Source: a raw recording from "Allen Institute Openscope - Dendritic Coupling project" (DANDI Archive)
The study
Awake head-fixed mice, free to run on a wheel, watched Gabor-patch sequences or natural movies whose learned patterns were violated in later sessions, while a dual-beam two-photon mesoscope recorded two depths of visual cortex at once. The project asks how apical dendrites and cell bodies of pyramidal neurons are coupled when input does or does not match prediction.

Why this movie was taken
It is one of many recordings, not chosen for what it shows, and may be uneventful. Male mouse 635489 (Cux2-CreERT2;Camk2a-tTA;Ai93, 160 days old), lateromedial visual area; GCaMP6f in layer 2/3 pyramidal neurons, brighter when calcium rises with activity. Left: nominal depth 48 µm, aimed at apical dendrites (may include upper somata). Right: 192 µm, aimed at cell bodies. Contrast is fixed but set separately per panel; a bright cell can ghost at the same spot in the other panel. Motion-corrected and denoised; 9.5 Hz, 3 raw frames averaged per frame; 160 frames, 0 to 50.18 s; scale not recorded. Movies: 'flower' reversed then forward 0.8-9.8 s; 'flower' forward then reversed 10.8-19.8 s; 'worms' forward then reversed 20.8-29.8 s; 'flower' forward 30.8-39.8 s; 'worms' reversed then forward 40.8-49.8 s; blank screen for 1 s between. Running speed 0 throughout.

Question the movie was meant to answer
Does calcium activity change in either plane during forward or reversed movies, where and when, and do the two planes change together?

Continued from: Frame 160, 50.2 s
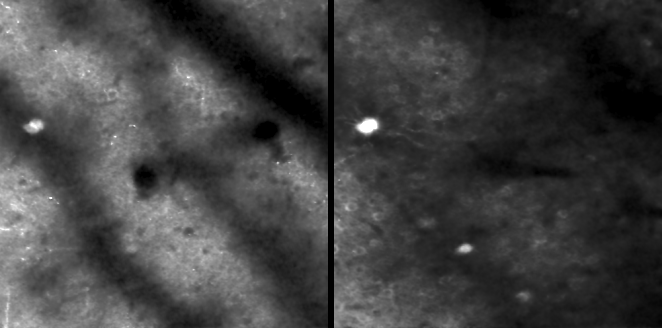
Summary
Layer 2/3 pyramidal neurons spike in sparse, changing groups, and GCaMP6f reports the calcium that enters somata and dendrites. Throughout the films and blanks, scattered deep somata brightened briefly, losing half their rise in about 0.6 s. A few filled cells behaved differently, with large rises lasting seconds.

Two deep pairs matter. The pair brightest at 0 s was unloading calcium from the start, was dim by 9.2 s and fired once more at 27.8 s. The pair that bursts later is a second one.

This second pair and a filled soma rose together near 17.0, 24.9, 29.0 and 37.6 s, and shallow edge neurites flared each time. The arbor beside the large vessel joined only at 24.9 and 37.6 s. The pair rose nearly alone at 41.7 and 49.2 s. The pair led at 17.0 s and the filled soma at 24.3 s, so the order was not fixed. Thin dendrites generally lost signal before somata, although saturation hid the somata's early decline.

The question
Partly. Calcium changed in both planes during forward and reversed playback, but with no consistent link to direction, film or offset. A simple threshold count gives about 2.3 deep events per second during forward and 2.7 during reversed playback, if the mixed films turn halfway. The deep plane changed mostly through scattered somata, usually without a shallow partner.

The planes clearly changed together at 17.0, 24.9, 29.0 and 37.6 s. Shallow spots matching the filled cells are probably ghosts. The best candidate for true coupling is a single shallow punctum that followed the pair at every surge, including those without the edge neurites (correlation of frame-to-frame changes 0.79), with little change beneath it. It did so again (0.75) in a recording of the same field a day earlier, during a blank screen and Gabor patches. The edge neurites did not: that day they flared repeatedly, independently of the pair (0.04), so they probably belong to other cells. No soma was traced to a shallow dendrite, and each sequence ran once or twice in this clip, so shared input remains possible.

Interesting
1. A small ensemble recurs with changing members. It fired in different films and directions, at irregular intervals. The day before, the pair and filled soma also burst without natural movies, and the pair rose once under a blank screen. Internally generated activity could drive it. I am confident of the recurrence and fairly sure the films are not required. Longer recordings with repeated films and blanks, plus pupil tracking, would test the cause.

2. The arbor fills to different extents. At 37.6 s it shows a continuous trunk and side branches that are faint or missing at 24.9 s. This could be branch-specific dendritic activity, but spike number or a small axial shift could mimic it, and its brightest segments saturate; confidence is moderate to low. Volumetric imaging that traces its soma, with simultaneous electrical recording, would separate these.

3. The cells with the largest, longest events already look filled. They took about 1.3 to 1.9 s to lose half their signal, two to three times longer than ordinary somata. High indicator levels could slow calcium clearance, mark unhealthy excitability, or simply make ordinary bursts conspicuous. Other studies exclude nucleus-filled cells (PMC6974354), and large epileptiform events were seen in 1 of 7 mice of this genotype (PMC5604087); here most neurons stayed quiet during the bursts. I am confident of the association in these few cells, not of its cause. Comparing nuclear signal with decay time across cells, and repeating with a lower-expression line, would test it.

